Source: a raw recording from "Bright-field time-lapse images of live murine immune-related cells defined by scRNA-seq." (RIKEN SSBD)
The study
The depositors filmed single live mouse cells in bright field, then isolated each with an automated cell picker and profiled it by single-cell RNA sequencing, which gave its type. One set covers three cell lines (T cell, leukemia, hematopoietic progenitor); the other covers primary peripheral blood mononuclear cells (CD4+ T, CD8+ T and B cells).

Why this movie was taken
It is one of many recordings pairing a cell's label-free appearance over time with its sequencing-defined type. This cell was typed as a primary CD4+ T cell. Nikon Ti2-E inverted microscope, 20x objective, transmitted light, one focal plane. Grey levels are optical contrast and depend on focus; there is no reporter. 30 frames, 1 min apart, 0 to 29 min. The field is a 32 x 32 µm crop, enlarged 4x (bicubic) from 100 x 100 pixels to 0.08 µm per pixel, so the enlargement adds no real detail. Contrast is fixed; no frames were dropped or averaged. The crop appears to be re-centred on the cell in each frame (inferred), so travel across the dish cannot be read. No treatment, stimulus or control is recorded; medium, temperature and substrate are unknown. The recording was not chosen for any event.

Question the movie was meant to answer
What do the outline, size and internal texture of this cell look like over 29 min, and do they change?

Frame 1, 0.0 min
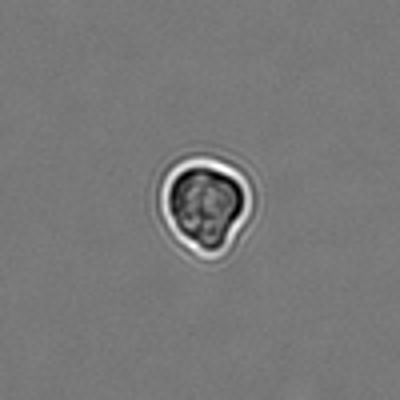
This primary CD4+ T cell is already polarised: it has a rounded main body and one blunt protrusion, so its cortex is not uniformly tensed into the sphere expected of a fully relaxed, unattached lymphocyte. It measures roughly 6 to 7 µm across, which fits a small, resting mouse T cell better than an enlarged, dividing blast. In such cells a nucleus packed with condensed chromatin fills most of the volume, leaving a thin shell of cytoplasm. The mottled patches across the broad body are probably chromatin domains, while the small granular spots in and beside the protrusion could be mitochondria or vesicles gathered where the cytoplasm is thickest. Without a label neither can be confirmed.

In other T cells, actin polymerisation pushes the front outward, while myosin II contracts the rear into a uropod, which often holds the organelles. This protrusion could be a uropod, a pseudopod or a bleb, and a single frame cannot say which. The smooth, continuous boundary shows no sign of fragmentation, so the cell looks intact.

The recording asks whether this unstimulated-as-far-as-recorded cell holds or remodels its shape over 29 minutes. Because the crop probably follows the cell, shape change will be readable but migration will not.

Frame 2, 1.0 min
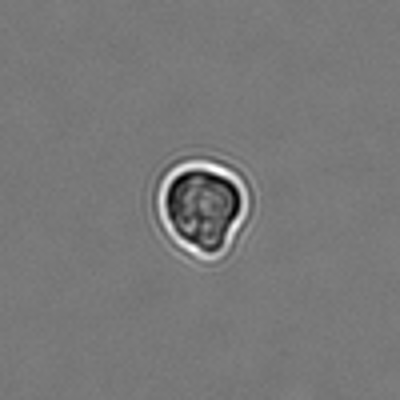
The T cell holds its polarised shape over this minute: the blunt protrusion keeps its length and width, and the shallow concavity at its base remains. An uneven cortex is therefore being maintained, probably by a standing difference in actomyosin tension or membrane attachment between the body and the protrusion. In other cells, a typical bleb swells within seconds and is pulled back in a minute or two, so this persistence weakly favours a more stable structure such as a uropod. One interval cannot exclude a slow bleb or a pseudopod that has paused.

Inside, the granular spots in and beside the protrusion change slightly in contrast and arrangement, while the broader mottling of the body stays recognisable. Small organelles jostling in the cytoplasm beside a more constrained nucleus would fit, but a slight tilt of the cell or focus drift could look the same.

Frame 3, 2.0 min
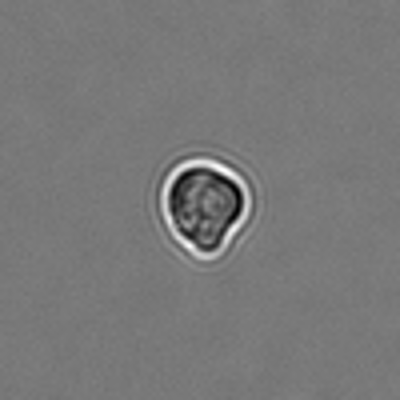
The T cell turns as a unit by about 8 degrees in the plane this minute, which accounts for nearly all of the apparent change around its protrusion. The tip swings to sit more squarely along the body's axis, and the rim, the granular spots and the mottling of the body all shift by the same angle. Once that turn is allowed for, the outline differs by hardly more than it did over the previous minute. The gentle concavity on one flank of the protrusion and a fainter indentation on the other both persist, so there is no good evidence that the cortex was remodelled. A cell that turns bodily is probably held only loosely by its substrate. Weak flow, thermal motion or small cortical forces could each produce a turn this small.

The protrusion has neither grown nor been withdrawn, which further weakens the case for a short-lived bleb; in other T cells a bleb expands and retracts in under a minute (PMC7028084). A uropod or a slow pseudopod both remain possible. The broad mottling of the body stays recognisable and overall size hardly changes, so there is no sign of swelling or shrinkage.

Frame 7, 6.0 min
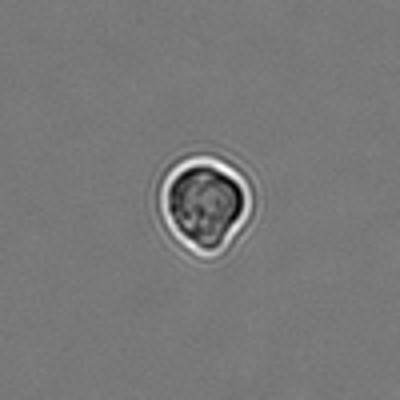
The T cell keeps its polarity through 6 min, with the protrusion on the same side and close to its original length. This makes a single short-lived bleb unlikely and points to a sustained cortical asymmetry. The base of the protrusion relaxes slightly: the faint indentation described at 2 min smooths into a nearly straight flank late in the interval, while the opposite flank stays gently concave. The neck is therefore a little less pinched, probably through a small local fall in actomyosin tension, although a slight roll of the cell could produce the same outline.

The interior changes more than the outline. A compact spot where body and protrusion meet sharpens from about 4 min and persists, next to a granule already visible at 2 min, and the mottling of the body is partly redrawn. Organelles shifting around the nucleus, or slight rotation of the nucleus, would explain this, but so would a small focus change. With no clear extension or retraction, uropod and paused pseudopod remain unresolved.

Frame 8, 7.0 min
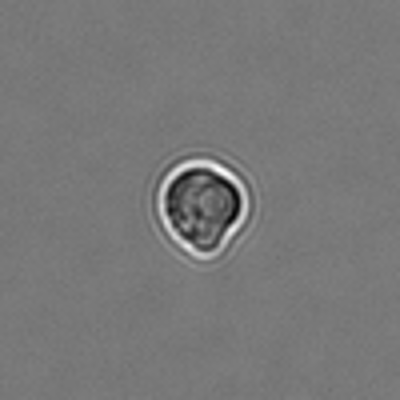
The T cell keeps its outline almost unchanged over this minute: the protrusion has the same length and direction, one flank stays gently concave and the other nearly straight. The slight relaxation of the neck seen by 6 min therefore neither continues nor clearly reverses, which suggests that cortical tension and outward pressure are close to balance.

The change is inside. A rounded domain about 2 µm across becomes better defined in the body, on the side of the concave flank, while a small dark spot within it fades. The compact spot where body and protrusion meet stays put, and the granule beside it loses contrast. The domain may be a region of the nucleus, such as looser chromatin bounded by denser chromatin, brought into view by a small rotation; a vacuole is less likely but possible. A slight focus shift could also redraw this texture without anything moving, so it is not firm evidence of nuclear reorganisation.

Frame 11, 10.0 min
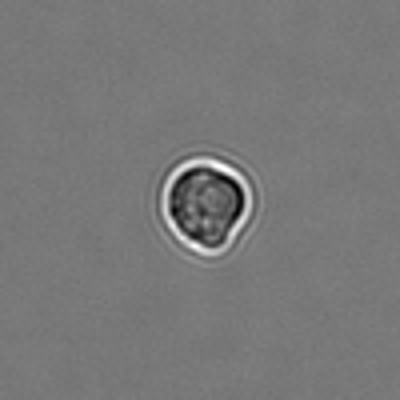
The T cell holds its shape until 9 min and then turns as a unit by about 8 degrees by 10 min. The protrusion's tip swings toward the concave flank and the straighter flank appears to round outward, but rim and interior turn by the same angle and the outline barely differs once that turn is removed. Cortical remodelling is therefore not needed to explain the new view, and the protrusion has not clearly merged with the body. The turn resembles the one at 2 min in size but runs the opposite way, as expected of a loosely held cell rocking in place.

A slower change may run underneath. The distance from the cell's centre to the protrusion's tip has fallen from about 3.6 µm at the start to about 3.5 µm, without loss of overall area. That is less than one camera pixel, but it fits a protrusion being drawn in very slowly.

The roughly 2 µm domain in the body stays recognisable throughout, which makes a passing focus flicker less likely, though not whether it is nuclear. The dark spot at the base of the protrusion also persists, while a neighbouring granule brightens. The organelle-rich side therefore keeps its general layout, compatible with a uropod but not proof of one.

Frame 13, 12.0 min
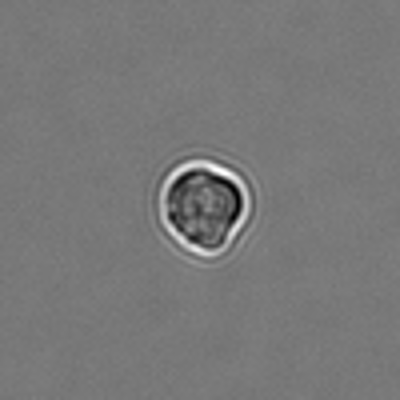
The T cell keeps its protrusion and turns about 5 degrees by 11 min, then partly back by 12 min, with almost no change in shape. The shoulder opposite the protrusion flattens and looks faintly dented, and the straight flank keeps its line, but these differences are at the limit of what the outline can show. Any local change in actomyosin tension is correspondingly small.

The protrusion itself has been shortening slowly: its tip lies about 3.4 µm from the cell's centre, against 3.6 µm at the start. The shift is smaller than a camera pixel but has built up steadily, while overall area is nearly constant. Slow retraction into the body would explain it, as would a gradual roll. Its identity remains open.

The interior changes more than the cortex. The roughly 2 µm domain loses its clean boundary and breaks into smaller patches, granules near the base of the protrusion lose contrast, and the central texture does not turn quite in step with the rim. A dark spot near the middle of the cell persists. The loss of a smooth rim fits chromatin seen at a changing angle better than a vacuole, but drifting focus could also do this.

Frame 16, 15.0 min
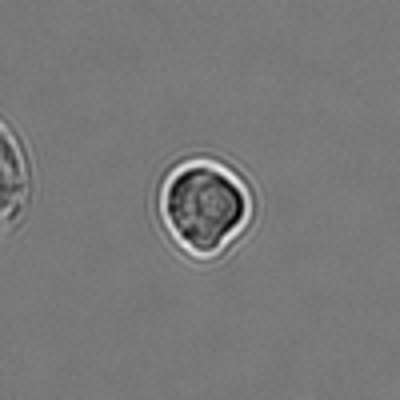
The T cell turns back by about 13 degrees, mostly between 13 and 14 min, and this explains most of its new outline. The tip swings away from the concave flank with the rim, and the protrusion keeps its length. Some real reshaping may remain: the concavity deepens slightly by 15 min, to about what it was at 12 min, and the faintly dented shoulder opposite the protrusion becomes a flatter, nearly straight edge. Both changes are around 0.1 µm or less, so the cortex is close to steady apart from perhaps a little local tightening.

Inside, dark material gathers into a compact spot at the base of the opposite flank, possibly clustered organelles. A rounded domain, now about 2.5 µm across, regains a dark arc along one side. If it is the earlier domain, its loss of outline at 12 min was reversible and says less against a vacuole than it seemed; changing angle or focus remains likely.

At 15 min, what is probably another cell enters the field about 10 µm away without touching this one, so contact cannot explain these changes.

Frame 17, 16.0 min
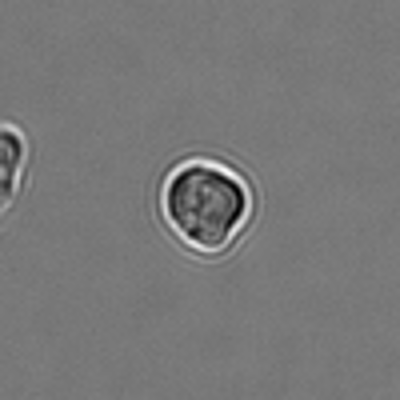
The T cell begins its largest change of the recording so far. Its projected area falls by about 3% in one minute, after 15 min of near constancy, and its interior is redrawn more than in any earlier interval. The rim turns by about 10 degrees, but the texture near the middle does not turn with it. The protrusion shortens only slightly, by roughly 0.1 to 0.2 µm, while its hollow becomes shallower; the side of the body opposite it pulls in by a similar amount. Cortical contraction that draws both ends inward, pushing the contents along the optical axis, would explain this. So would the long axis tipping out of the focal plane, which would foreshorten both ends and show a new slice of the interior. The two cannot be separated here, and true volume loss is also possible.

The compact dark spot stays at the base of the opposite flank, so this probable organelle cluster remains tied to the protrusion's side. The dark arc of the 2.5 µm domain breaks into patches again, as expected if the viewing angle has changed.

The neighbour's visible edge narrows, but whether it changed shape or moved is unclear. It still does not touch this cell.

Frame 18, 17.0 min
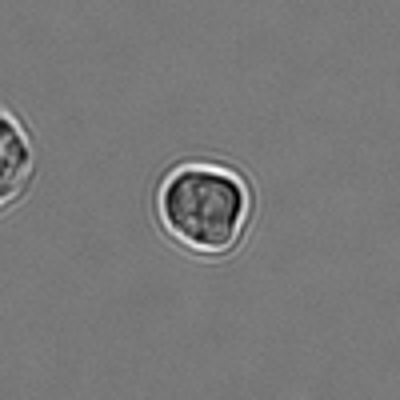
The T cell mainly turns as a unit this minute, by roughly 10 to 15 degrees in the plane, continuing the way its rim turned at 16 min. The protrusion, the flattened edge opposite it and the compact dark spot at its base all shift around the body in the same sense. This suggests a loosely held cell, turned by thermal motion, drift in the medium or small cortical forces. A free sphere of this size in watery medium would be expected to turn by tens of degrees per minute from thermal motion alone, so an active force is not required.

Some reshaping remains: the hollow beside the protrusion becomes shallower and the end broader, so the protrusion merges further into the body, and projected area falls by another 1 to 2%, though the cell's longest dimension is unchanged. Slight relaxation of the neck would fit, as would a roll. The probable organelle cluster stays beside the protrusion, while features near the middle seem to turn a little less, perhaps because the nucleus lags or the focal slice changes.

The neighbour now shows a more angular edge, but still does not touch this cell.

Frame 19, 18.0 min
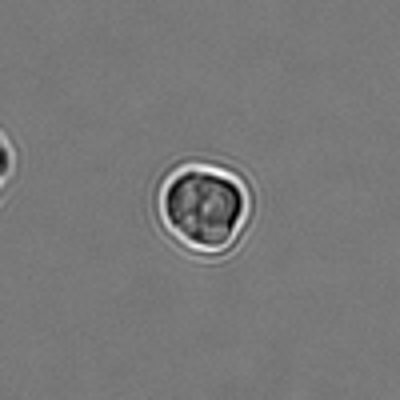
The T cell turns slightly back, by about 5 degrees, while it goes on drawing in its protrusion. The tip lies about 0.15 µm closer to the cell's centre, the hollow on its flank has almost gone, and projected area falls by another 2%. The cell is therefore not yet in force balance: continued cortical contraction at the protrusion, with relaxation of the neck, would explain the change, and so would a further roll out of the focal plane.

Inside, the compact dark spot beside the protrusion loses contrast, while the protrusion becomes more uniformly pale and more clearly set off from the body. The rounded domain regains curved bands around a brighter centre. Probable organelles may be dispersing beside a nucleus that fills the body, but a slight focus or angle change would explain both without any rearrangement.

The neighbour's near edge recedes by roughly 1.5 µm relative to this cell, through movement apart or retraction of its edge. It is now about 12 µm away, and there is no sign that the two are interacting.

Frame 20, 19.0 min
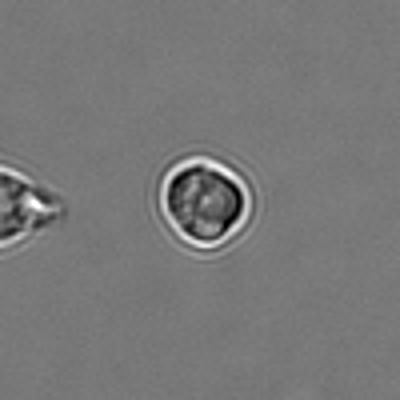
The T cell completes the loss of its protrusion's neck and turns back by about 15 degrees, undoing the turn it made by 17 min. The flank of the former protrusion, nearly straight at 18 min, now bulges gently outward, leaving a blunt, rounded diamond. The distance from centre to tip has fallen to about 3.1 µm, close to the radius opposite. Projected area is about 7% below its 15 min value. A cell that became roughly half a micrometre thicker would lose that much area at constant volume, so contraction into a rounder body is a reasonable reading; partial tilting of the protrusion or mild volume loss is also possible.

Inside, the site of the former protrusion brightens into a distinct, rounder pale patch beside the curved dark border of the larger domain. The internal asymmetry therefore outlasts the outer neck, as organelle-poor cytoplasm beside a nucleus might, though a vacuole, a tilted protrusion or a focal change is possible.

A tapered cell with coarse internal granules now reaches about 4 µm farther into the field, its tip still roughly 8 µm from this one. If it is the earlier neighbour, the recession at 18 min was brief. Extension, migration or relative drift could explain its advance, and a single pointed end cannot distinguish a leading edge from a uropod. The two cells do not touch.

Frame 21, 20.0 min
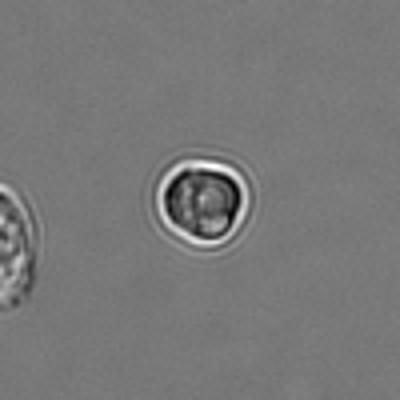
The T cell stops rounding up and settles into a blunt, lopsided triangle without further loss of area. It turns in the plane by about 20 degrees, reversing the turn at 19 min: the flattened edge opposite the former protrusion and the pale patch shift around the cell in the same sense. Rotation accounts for nearly all of the new outline. The slight hollow on the granular side was already present at 18 min, so it needs no new local rise in tension. Large turns in alternating directions fit a cell weakly held and jostled by thermal motion or flow better than one turning itself steadily.

Inside, the rounded domain shows clearer curved bands, with the pale patch, brighter again, as a distinct compartment beside it. That persistence suggests a lasting internal asymmetry, still compatible with organelle-poor cytoplasm next to a nucleus.

The neighbour replaces its pointed end with a broad, curved edge, which is too different for simple drift. Reshaping within a minute suggests a motile, amoeboid leukocyte. Its coarse granularity does not identify it, since lymphocytes in other recordings of this set can look equally granular. It now lies about 10 µm away, so contact still cannot explain the T cell's changes.

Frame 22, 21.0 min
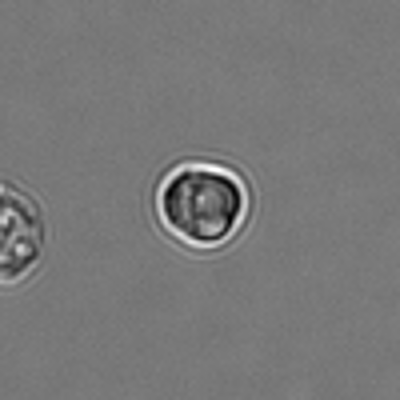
The T cell holds the blunt, lopsided triangle it reached by 20 min, and its turning nearly stops. The flattened edge opposite the former protrusion and the slightly hollow flank on the granular side keep their places, so cortical tension and internal pressure again seem close to balance. Inside, the pale patch persists next to the rounded domain, whose curved bands only soften slightly, within what focus could produce. The compartment layout surviving a pause in rotation fits a stable arrangement of nucleus and cytoplasm, though it does not identify either.

The neighbour is far more active. Its visible part shortens from about 10 to 8 µm along its length and becomes rounder, with a blunt bulge toward the T cell, while its coarse interior is redrawn around a bright spot about 1 µm wide, possibly a vesicle. This strengthens the case for an amoeboid leukocyte, probably driven by rapid actomyosin remodelling. It remains roughly 9 µm away, and the T cell shows no matching response.

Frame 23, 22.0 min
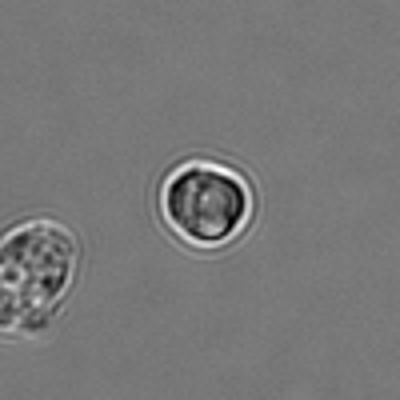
The T cell turns back as a unit by about 8 degrees and otherwise keeps its shape. The rim, the curved bands and the pale patch all shift by the same angle, and once that turn is allowed for the outline is nearly unchanged, so the flank that seems to fill outward and the edge that seems to flatten are the same lopsided triangle seen at a new angle. Cortical tension and internal pressure therefore stay close to balance. Overall area is constant, and the interior keeps its pattern almost exactly, which suggests that little is moving inside the cell.

The neighbour brings more of its body into view, its near edge advancing roughly 2 to 3 µm and much of its displacement running past the T cell rather than straight at it. It is larger, with a fainter rim and many discrete granules, as expected of a flatter, spread cell; a monocyte or a motile lymphocyte would both fit. A thin, ragged margin on the side away from the T cell could be a lamella or a trailing edge. About 7 µm still separates the two cells.

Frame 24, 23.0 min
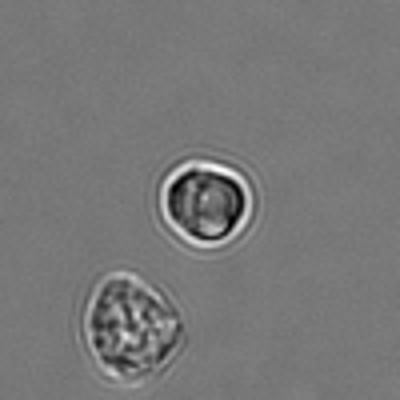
The T cell rests in the shape it reached earlier: its flattened edge, corner, curved bands and pale patch all keep their places, with only minor contrast changes inside. That shape has therefore become a temporary balance between cortical tension and internal pressure.

The neighbour comes fully into view as a granular cell about 8 by 9 to 10 µm after shifting about 9 µm relative to the T cell, mostly past it. Such a step is fast but within the range of crawling leukocytes: neutrophils reach it in other studies, and T cells average more than 10 µm/min inside lymph nodes (PMC4865483). Mononuclear preparations are meant to exclude granulocytes, though some can remain, so a motile lymphocyte or a monocyte is at least as likely. Drift of either cell could contribute, but not explain the change from a rounded front to a teardrop. The point faces roughly along the travel, with a pale, granule-poor wedge behind it, as actin-rich leading cytoplasm would look. The ragged margin at 22 min lay partly on the advancing side, which favours a lamella. The gap narrows to about 4 to 5 µm without a visible T cell response.

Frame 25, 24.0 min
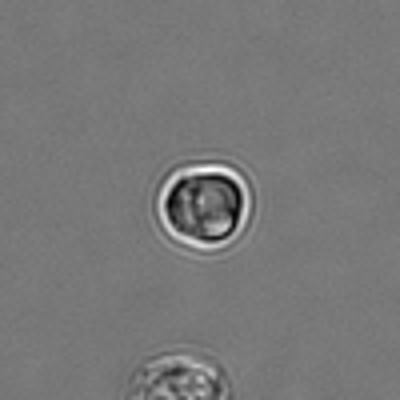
The T cell turns as a unit again, by roughly 20 degrees in the plane, ending the pause seen at 23 min. The flattened edge, the straight flank across from it, the long pale band and the pale patch all shift in the same sense, and rotation explains essentially the whole of the new outline. Because the pale patch and the rounded domain turn with the rim, the internal asymmetry appears mechanically coupled to the cortex, as a nucleus filling most of the cell would be.

The neighbour moves away before touching, widening the gap to about 8 µm and leaving only part of its body in view. Its displacement runs partly sideways to its earlier point, so that point was at best a rough guide to its direction. The visible end is now rounded, with a faint, thin margin on one side that could be spread cytoplasm. The T cell's turn coincides with this departure, but without contact it is more likely thermal motion, drift or its own cortical forces.

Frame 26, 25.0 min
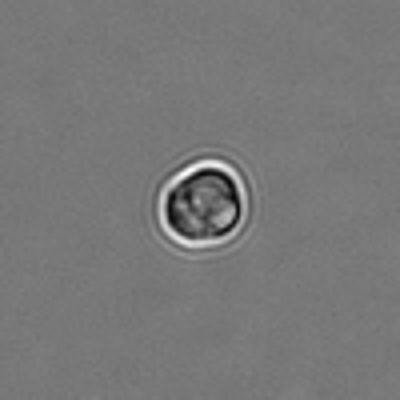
The T cell keeps turning as a unit, now faster, by roughly 25 to 30 degrees in the plane. The flattened edge, the straight flank across from it, the pale band and the pale patch all rotate in the same sense and by similar amounts, and rotation explains nearly all of the new outline. Its overall size hardly changes. Outline and interior moving together strengthens the case for a nucleus-filled body coupled to its cortex, and for a cell held only loosely by its substrate.

Small differences remain inside: the patch becomes slightly duller and more angular and the band breaks into shorter pieces. A small roll or focus change could produce both.

The neighbour has left the field, so it now lies beyond the roughly 12 µm of empty space on that side. The T cell turns faster without it nearby, which further weakens any link between the two. Thermal rotation, fluid drift or the cell's own weak cortical forces remain likelier causes.

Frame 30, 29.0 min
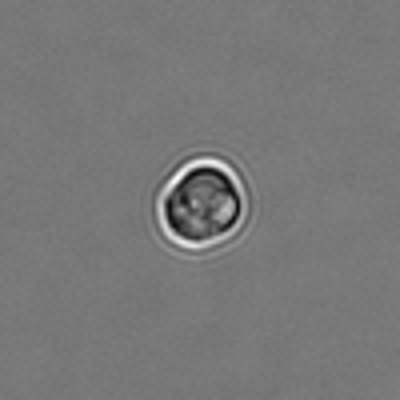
The T cell nearly stops turning and then rocks in place. It swings a few degrees by 26 to 27 min, returns by 28 min almost to its 25 min position, and turns about 12 degrees the first way again by 29 min. The flattened edge, pale patch and dark internal spot move together, so the nucleus-filled interior still follows the cortex. These swings are well below the tens of degrees per minute expected from thermal rotation of a free sphere this size, which probably means weak adhesion or surface drag rather than an active force.

The lopsided shape hardly changes, and once the turning is removed the interior is almost identical from minute to minute. Such stillness fits a quiet lymphocyte with little myosin-driven or other ATP-dependent stirring; in live T cells, blocking myosin II reduced the movement of internal features, and ATP depletion produced a similar change in their organisation (PMC8508806). Declining activity cannot be excluded without a viability marker.

Overall, the cell shortened its protrusion slowly and then lost it over a few minutes, with about 7% less projected area, of which it regained only 1 to 2%. It did not fragment, bleb or re-extend. This is mild cortical remodelling, a tilt, or both, and it does not settle whether the protrusion was a uropod or pseudopod.

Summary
This small CD4+ T cell is unusually still. Its shape probably reflects a balance between actomyosin tension in the cortex, internal pressure and a stiff nucleus filling most of its volume. For 15 min it kept one blunt protrusion, whose tip crept inward by about 0.2 µm; most apparent reshaping in that time was the whole cell turning back and forth by up to 13 degrees. Between 15 and 19 min came the one clear change. The protrusion and its neck were lost, projected area fell by about 7%, the interior was redrawn and a pale patch appeared at the protrusion's former site. The blunt, lopsided triangle that resulted lasted to 29 min. The cell turned more after 15 min (about 15 degrees per minute between 15 and 25 min, against 5 before), in alternating directions until 22 min and then by some 50 degrees one way at 24 to 25 min, so it was probably loosely held. A motile neighbour appeared from 15 to 24 min and came within about 5 µm at 23 min, but never visibly touched it. The T cell showed no swelling, fragmentation or division.

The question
The movie answers this partly. The outline clearly changes: the cell has a protrusion from 0 to 15 min and is compact by 19 min. Its longest dimension falls from 6.8 to 6.2 µm and its width from about 5.9 to 5.5 µm. Volume cannot be measured from one focal plane: a cell about half a micrometre thicker would lose that area at constant volume, and a tilt of the long axis could also account for it. Texture changes from mottling with small granules to curved bands beside a pale patch, mostly between 15 and 20 min. Before and after, it mainly turns with the cell. Whether organelles or chromatin moved is unclear. Travel across the dish cannot be read.

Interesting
1. The pale patch appears as the protrusion goes, between 18 and 20 min at the same place, and then turns with the cell through 29 min. It may be organelle-poor cytoplasm beside an off-centre nucleus, a vacuole, or the protrusion itself tilted along the line of sight, which would mean it was never withdrawn. I am confident it persists, but not what it is. DNA, membrane and mitochondrial dyes with z-stacks would test this.

2. The interior is nearly frozen. Corrected for rotation, its texture matches from minute to minute far more closely (typical correlation 0.94) than in five other lymphocytes of this dataset (0.5 to 0.6), which also reshape more. Deep quiescence would fit, as would low ATP or declining health; in live T cells, inhibiting myosin II slows internal features and ATP depletion alters their organisation similarly (PMC8508806). The motile neighbour argues that the medium and temperature supported movement. A viability dye and F-actin and myosin II imaging would separate these.

3. The neighbour reshapes within a minute and moves about 9 µm relative to the T cell between 22 and 23 min. T cells reach such speeds in lymph nodes (PMC4865483), typed lymphocytes here look similarly granular, and a mononuclear preparation should contain few granulocytes, so a motile lymphocyte or a monocyte is at least as likely as a granulocyte. CD3, CD19, Ly6C and Ly6G staining would identify it, and uncropped tracking would separate migration from drift. I doubt that it affected the T cell: the area loss began while it was still about 10 µm away, and the fastest turn came after it left.

